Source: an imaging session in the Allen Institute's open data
# A motionless minute divides the VIP cells of visual cortex

VIP interneurons are best known for switching on when a mouse runs. This mouse never ran. In a little over an hour she moved her wheel forward by a net 33 cm. Yet her deeper VIP cells had their most active minute by far when the wheel was at its stillest. About 45 minutes into the session they broke into 68 seconds of bursting. The tissue slowly dimmed, and the episode ended as she stirred. It has several marks of REM sleep, although nothing recorded here can confirm that.

Whatever the state was, it divided the population. Small fidgets excited nearly every VIP cell, but the motionless episode recruited only a third of them. During the rest of the hour, these tended to be the cells with the weakest form of the textbook VIP response to vision, which is excitation by faint patterns and suppression by strong ones.

## The circuit and the experiment

VIP cells, named for the vasoactive intestinal peptide they make, are inhibitory neurons that mainly inhibit other inhibitory neurons. Their chief targets are somatostatin cells, which restrain the dendrites of pyramidal neurons. An active VIP cell therefore tends to release pyramidal cells from inhibition (Pfeffer et al., 2013). Somatostatin cells inhibit VIP cells in return. Other work has shown that this contest tips towards VIP cells during locomotion (Fu et al., 2014) and with faint stimuli, and towards somatostatin cells with strong stimuli (Millman et al., 2020). Acetylcholine also matters: in anaesthetised mice, stimulating the basal forebrain, its source, activated 84% of VIP cells in visual cortex (Alitto and Dan, 2013).

The animal here was a four-month-old female whose VIP cells carried the calcium indicator GCaMP6f. She sat head-fixed on a wheel, with no task and no reward. Movement and stillness are judged from that wheel alone. Eight planes of primary visual cortex, from 70 to 410 µm deep, were imaged about 9.5 times a second. Drifting gratings appeared in eight directions, for two seconds each, with one second of grey between them. In two "mixed contrast" blocks they drifted at 1 Hz and ranged from 5% to 80% contrast. In two "strong only" blocks they were all at 80% and drifted at 1 to 15 Hz. The 14-minute blocks alternated, with six minutes of grey screen at half time.

Of about 200 candidate cell bodies, 71 were distinct, clearly active cells away from the edge of the image. Cells seen in more than one plane count once. Activity is given in SD, the standard deviation of each cell's own signal outside the episode, so that bright and dim cells weigh equally. Population values are averages over cells, and ± marks a standard error.

## 1. Deep VIP cells burst for a minute while the mouse kept still

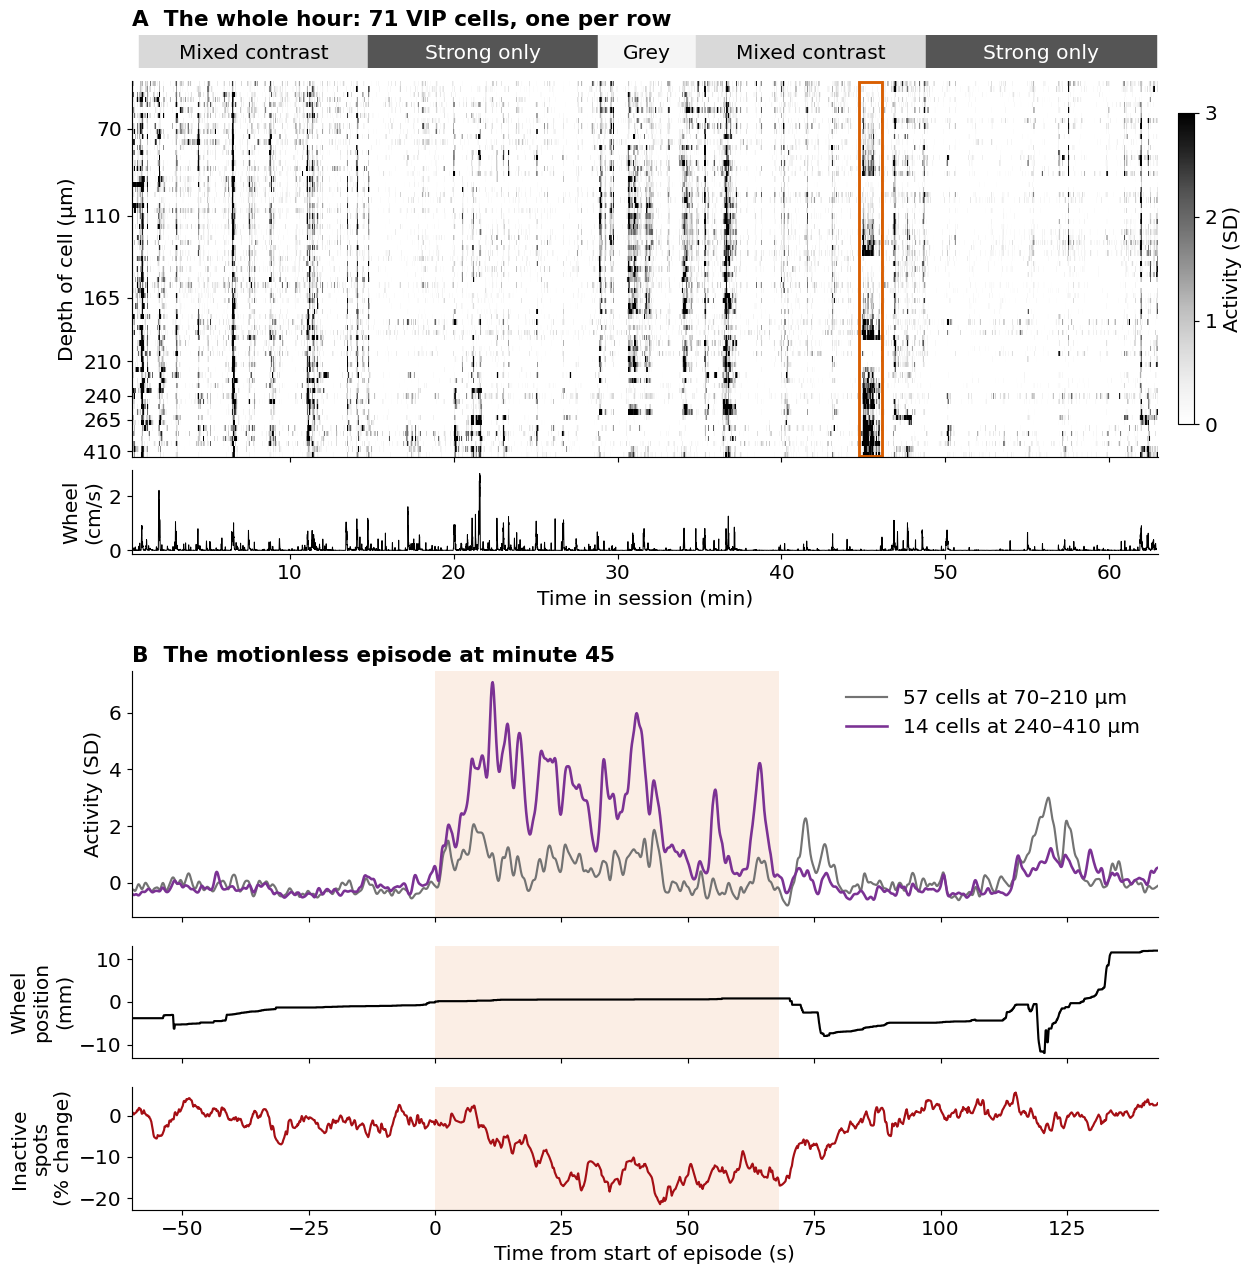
For most of the hour the VIP cells rose and fell together, in surges that appear as vertical stripes in panel A. Outside the episode there were 40 surges in which the population exceeded 1 SD. Of these, 36 came within three seconds of a wheel movement, where chance would give about 21. The longest lasted 24 seconds.

The episode broke that rule (panel B). The wheel moved less than a millimetre in 68 seconds, which made this stretch stiller than 99% of others of the same length. Meanwhile the 14 cells at 240 µm or deeper averaged 2.7 SD above their usual level. In no other stretch of that length did they exceed 0.9 SD. The 57 shallower cells averaged 0.5 SD. For 18 of the 71 cells this was the most active minute of the session. Bursting was nearly continuous for about 45 seconds and then broke into separate volleys. When it stopped, the mouse moved, and the shallower cells gave a burst of their own.

The bursts were real cellular signals. They rose and fell within seconds, they appeared in both images of cells caught in two planes, and they were 10 to 20 times larger in the deep cell bodies than in the surrounding tissue.

The tissue changed too. Forty small fluorescent spots with no activity of their own dimmed by a median of 15%, the deepest such dip of the session, although a briefer one at minute 20 came with no bursting. The dimming developed after the bursting had begun, and it reversed within about 15 seconds of the first movement. Twelve of the spots brightened instead, so the tissue probably also shifted slightly.

My best guess is a short bout of REM sleep. Head-fixed mice often fall asleep during imaging, and can do so with open eyes. In REM sleep their muscles go slack and their cortical arterioles widen by about a third, then narrow within seconds of waking (Turner et al., 2020). Blood absorbs light, so widening vessels would dim the image. The cholinergic neurons of the basal forebrain fire strongly in REM sleep, which would supply a drive to VIP cells without any movement.

There is some evidence against this reading. The cells still seemed to respond to the screen. Across the 21 gratings shown within the episode, those of 20% contrast or less raised activity by 0.54 SD, while stronger ones had no net effect (dependence on contrast, p = 0.02, a fragile result with so few trials). If the mouse was asleep, vision was probably still reaching her cortex. There is also no record here of brain waves, muscle tone or pupil size. A motionless waking state, such as freezing, remains possible.

## 2. The episode recruited the cells that strong gratings suppress least

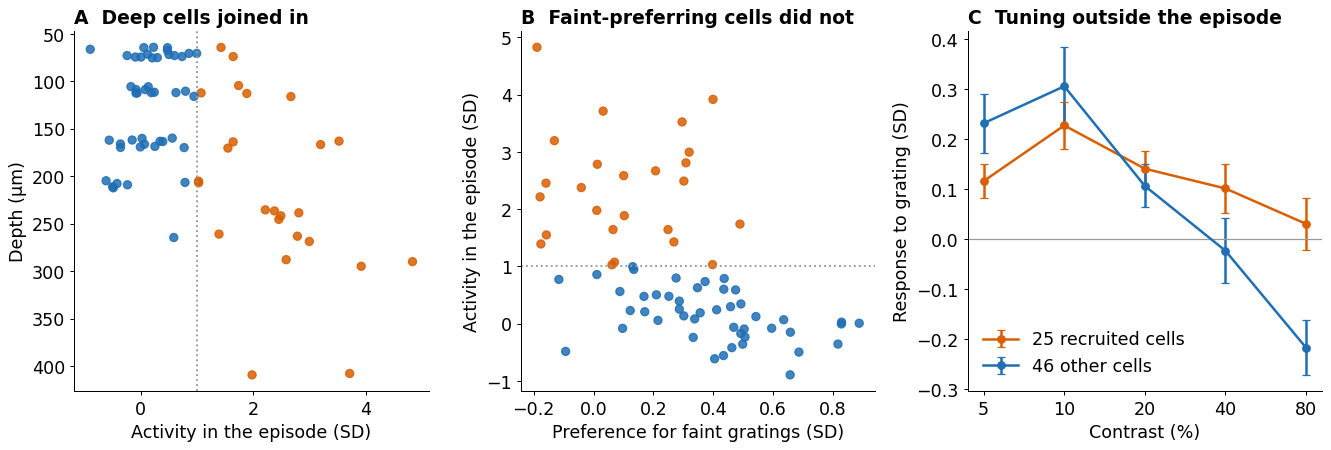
Twenty-five cells averaged more than 1 SD during the episode, and I call these recruited. Seventeen others fell below their usual level, which the dimming could explain. The pattern was stable: the cells ranked almost identically in the first and second halves of the episode (rank correlation 0.95).

Depth was one predictor (panel A). Thirteen of the 14 cells at 240 µm or deeper were recruited, against 12 of the 57 above them. That boundary was drawn after seeing the data, and the trend with depth vanishes if dim candidates without clear activity are included.

A cell's visual behaviour during the rest of the session was a second predictor (panel B). Its preference for faint gratings is its response at 5–10% contrast minus its response at 40–80%. The stronger that preference, the less the cell took part in the episode (rank correlation −0.62). Both groups were excited by 10% contrast, but they parted at 80% (panel C). There the recruited cells held steady, at +0.03 SD, while the other 46 fell by 0.22 SD. Over longer times the difference was one of degree. Going from the mixed to the strong-only blocks, the recruited cells lost 0.16 SD and the others lost 0.32 SD.

This relationship was not depth in disguise, because it held among cells in the same plane (−0.47). It held when preference came only from the first block, half an hour before the episode (−0.49). It was present in the episode's first ten seconds, before most of the dimming (−0.66), and it survived removal of the surrounding tissue's signal. It does depend on putting bright and dim cells on an equal footing. In plain fractional fluorescence, where bright cells dominate, it weakened to −0.19 and was not significant. Including all the dim and duplicate cell bodies weakened it to −0.24.

The cells form a continuum, and the two groups are a convenience. A plausible mechanism is that VIP cells differ in how much somatostatin inhibition they receive and in how strongly neuromodulators excite them. Molecular subtypes of interneuron in this area are known to differ in both their response to brain state and their acetylcholine receptors (Bugeon et al., 2022). Whether the recruited cells are one such subtype is unknown.

## 3. Faint gratings excite VIP cells, with no clear favourite direction

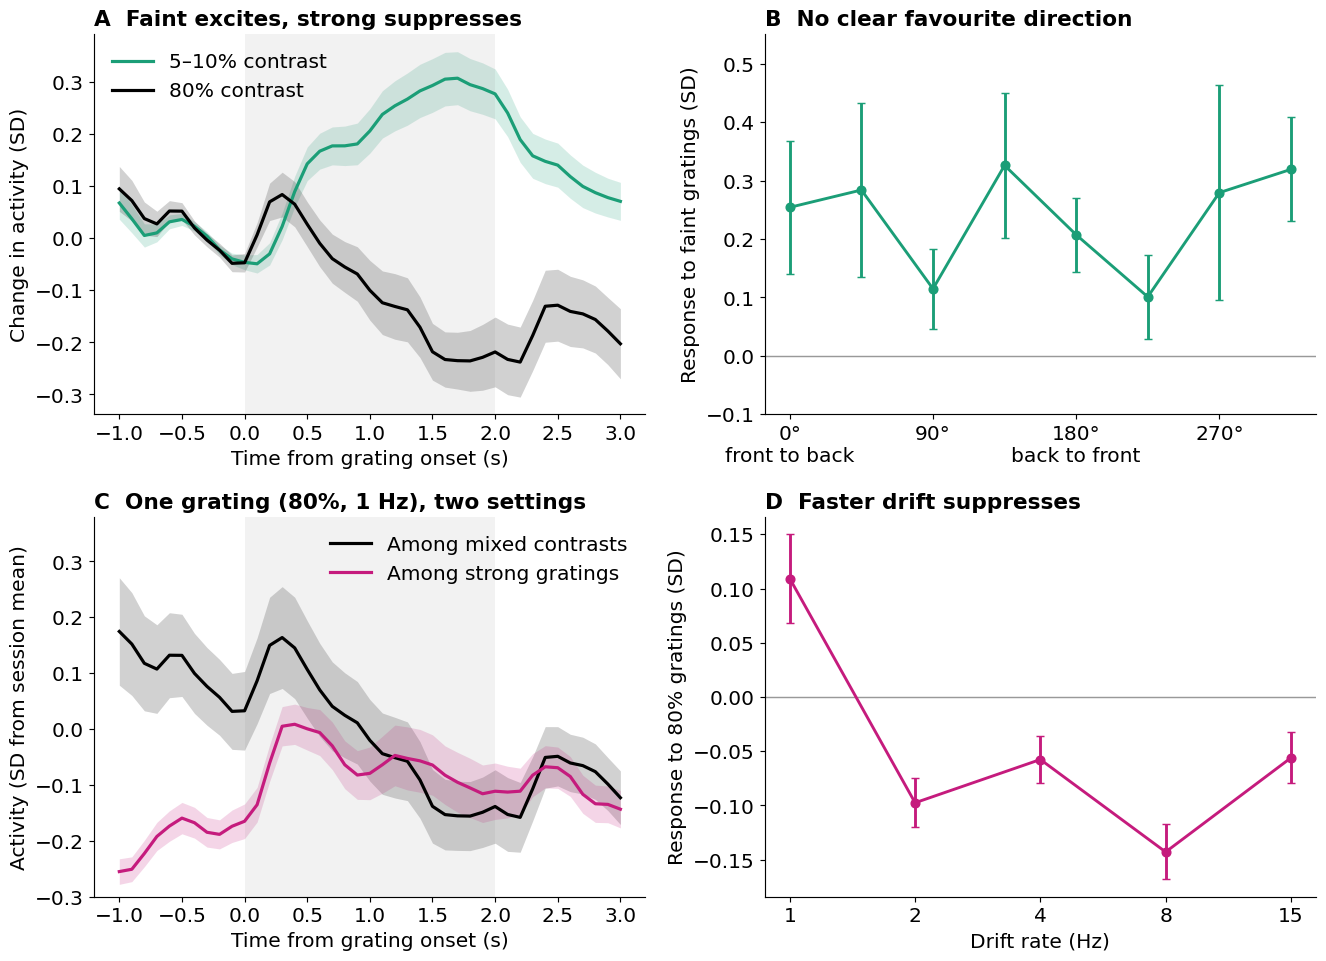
The standard contrast response was present (panel A). The population rose by 0.19 SD at 5% contrast and 0.28 SD at 10%, hardly changed at 40%, and fell by 0.13 SD at 80%. Fifty of the 71 cells responded significantly more to faint than to strong gratings, and only one did the reverse. The effect appeared in both mixed blocks and on trials with no wheel movement. It was slow: the gap between faint and strong reached half its size after one second and peaked at 1.7 seconds. That fits a contest in which somatostatin cells gradually gain the upper hand at high contrast, although the indicator also slows the signal.

The expected direction bias was not detected (panel B). Millman and colleagues found that nearly all VIP cells preferred faint gratings moving from front to back, the way the world moves past a running mouse. Their stationary mice responded weakly, and only to that motion. Here, front-to-back gratings and their two neighbouring directions gave 0.29 SD, while the opposite three gave 0.21 SD. The difference, 0.08 ± 0.09 SD, is within the noise, and the eight directions did not differ overall (p = 0.82). Only one cell was convincingly tuned for the direction of faint gratings.

A modest bias could have been missed. Still, these cells plainly detected faint motion that running would not produce. One possibility is that sensitivity to low contrast is a standing property of the circuit, while the front-to-back bias needs a more alert or more mobile animal.

## 4. A stream of strong gratings holds the population down

The strong-only blocks are the pale stretches in the first figure. During them the population spent 0.7% of its time above 1 SD, against 8.4% during mixed contrasts and grey screen. Sixty-seven of the 71 cells were less active than in the mixed blocks. The mouse fidgeted equally often in both settings, 0.8 times a minute, and the gap in average activity remained, at about half its size, when the wheel was still. Activity recovered between the two strong-only blocks, so fading of the indicator does not explain the drop. Each followed a mixed block, however, so waning alertness may contribute.

The same stimulus had a different effect in the two settings. One grating, at 80% contrast and 1 Hz, occurred in both kinds of block (panel C of the grating figure). Among mixed contrasts it lowered activity by 0.13 SD. Among strong gratings it raised activity by 0.11 SD (103 trials each, p < 0.001). The rise came almost entirely from the last block.

Part of the reversal lies in the starting point. The cells began at +0.08 SD in one setting and −0.17 SD in the other. In both they gave a brief rise, peaking near 0.3 seconds, and on average ended at almost the same level. Yet single trials that began high also tended to end high, and between trials with the same starting point the two settings still differed by 0.17 ± 0.06 SD. Adaptation of the inhibition that strong gratings recruit is one possible cause.

Faster gratings lowered activity even from this low start, by 0.06 to 0.14 SD at 2 to 15 Hz (panel D). All 23 cells that were significantly sensitive to drift rate responded most at 1 Hz. The likely explanation is that strong, fast gratings recruit more inhibition, and that one second of grey is too short for recovery. Somatostatin cells were not imaged, so their part is an inference.

## 5. A two-centimetre fidget is enough, and the cells follow it

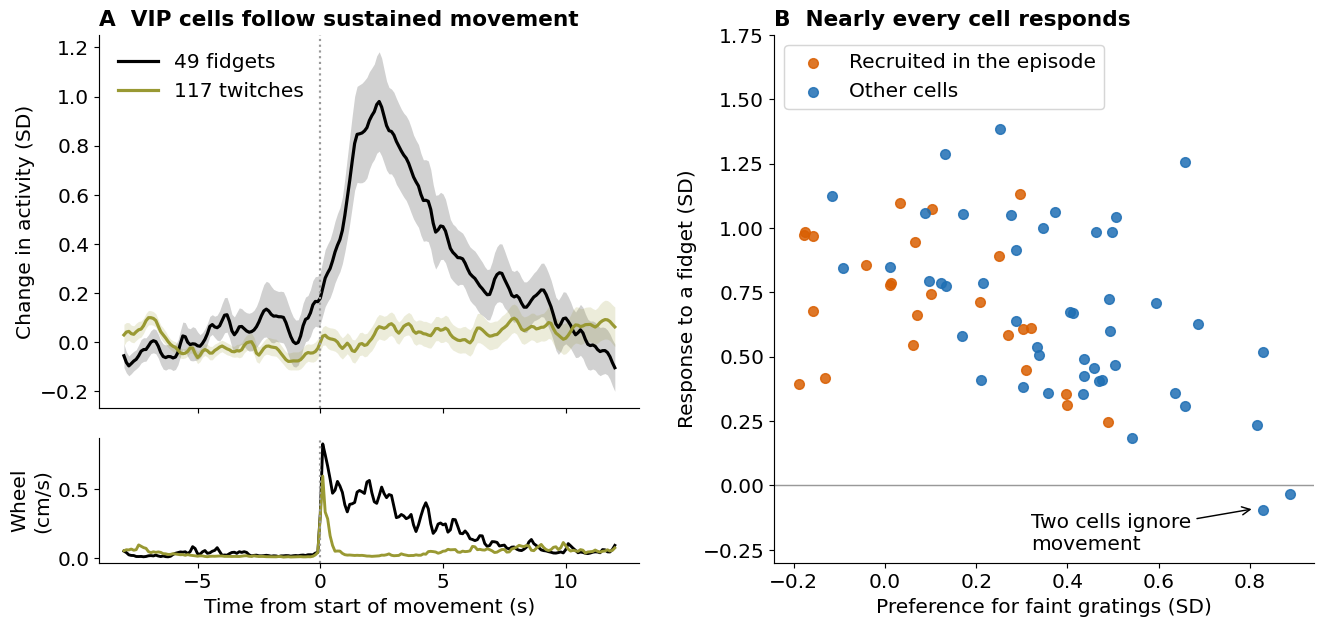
Running could not be studied, but much smaller movements proved potent. The mouse made 49 fidgets, in which she typically rocked the wheel through 2 cm over four seconds. Sixty-eight of the 71 cells were significantly excited, and none was significantly suppressed. The population rose by 0.69 ± 0.15 SD over the first four seconds. That average hides a steep decline, from about 1.4 SD in the first block to about 0.3 SD afterwards, which is close to the response to the best contrast. Recruited and other cells responded alike, at 0.71 and 0.67 SD. The inactive spots changed by only about 1%, so image motion is an unlikely cause.

On held-out stretches of the recording, wheel movement predicted 25% of the variation in population activity. The contrast, drift rate and timing of the gratings predicted 5%. Even in a mouse that hardly moved, the state of the body outweighed the screen.

The cells gave no reliable warning of a movement. In the two seconds before a fidget they were only 0.08 ± 0.09 SD above baseline, and no single cell rose significantly. Activity reached half its peak 0.9 seconds after the wheel began to turn, and peaked at 2.4 seconds. The response grew with the size of the movement. Twitches lasting under a second, of which there were 117, turned the wheel by only a millimetre or two and produced essentially nothing (0.02 ± 0.04 SD). Movements of more than 3 cm produced about 1.4 SD. The drive may be the arousal that accompanies movement, perhaps carried by acetylcholine, but a signal proportional to the movement itself would look much the same.

Fidgets evoked less during the strong-only blocks than at other times, 0.36 against 0.95 SD, as if visual suppression could veto arousal. However, the whole difference came from the first half of the session. In the second half the responses were 0.33 and 0.36 SD, so declining alertness could explain it equally well.

## 6. A few cells break the rules

Two cells, at 70 and 165 µm, ignored movement, the very thing VIP cells are known for. Their fidget responses were −0.03 and −0.09 SD, and their average activity did not change in the episode. They were far from silent. They had the two strongest preferences for faint gratings in the population, 0.89 and 0.83 SD against a median of 0.30, and showed that preference in both mixed blocks. They appear to take their orders mainly from vision.

A cell at 290 µm did the opposite of most VIP cells. It was nearly silent on the grey screen, with 0.7 large calcium transients a minute, but active during gratings of either kind. It produced about 5 and 2 a minute in the two mixed blocks, and 6.4 and 4.1 in the strong-only blocks, which quietened almost everything else. In the motionless episode it produced 25 in 68 seconds. Another cell in the same plane was the most strongly recruited of all, at 4.8 SD. Such cells may receive more direct visual excitation, or less somatostatin inhibition, than their shallower relatives. They were picked out as extremes, and show the range of the class more than its typical behaviour.

## What this says about the circuit

In this mouse, VIP cells combined three influences. Sustained movement raised nearly all of them. Strong visual patterns lowered most of them, for seconds with one grating and for minutes during a stream of gratings. A third influence appeared once, in stillness, and favoured the deeper cells and those least subject to visual suppression.

The first two agree with other work. The third rests on one event in one animal, and its identity as REM sleep is a guess. It does show that a stationary wheel need not mean quiet VIP cells, and that cells which act as one during movement can part company in another state. If they also contact different targets, the cortex could lift inhibition from different circuits in different states.

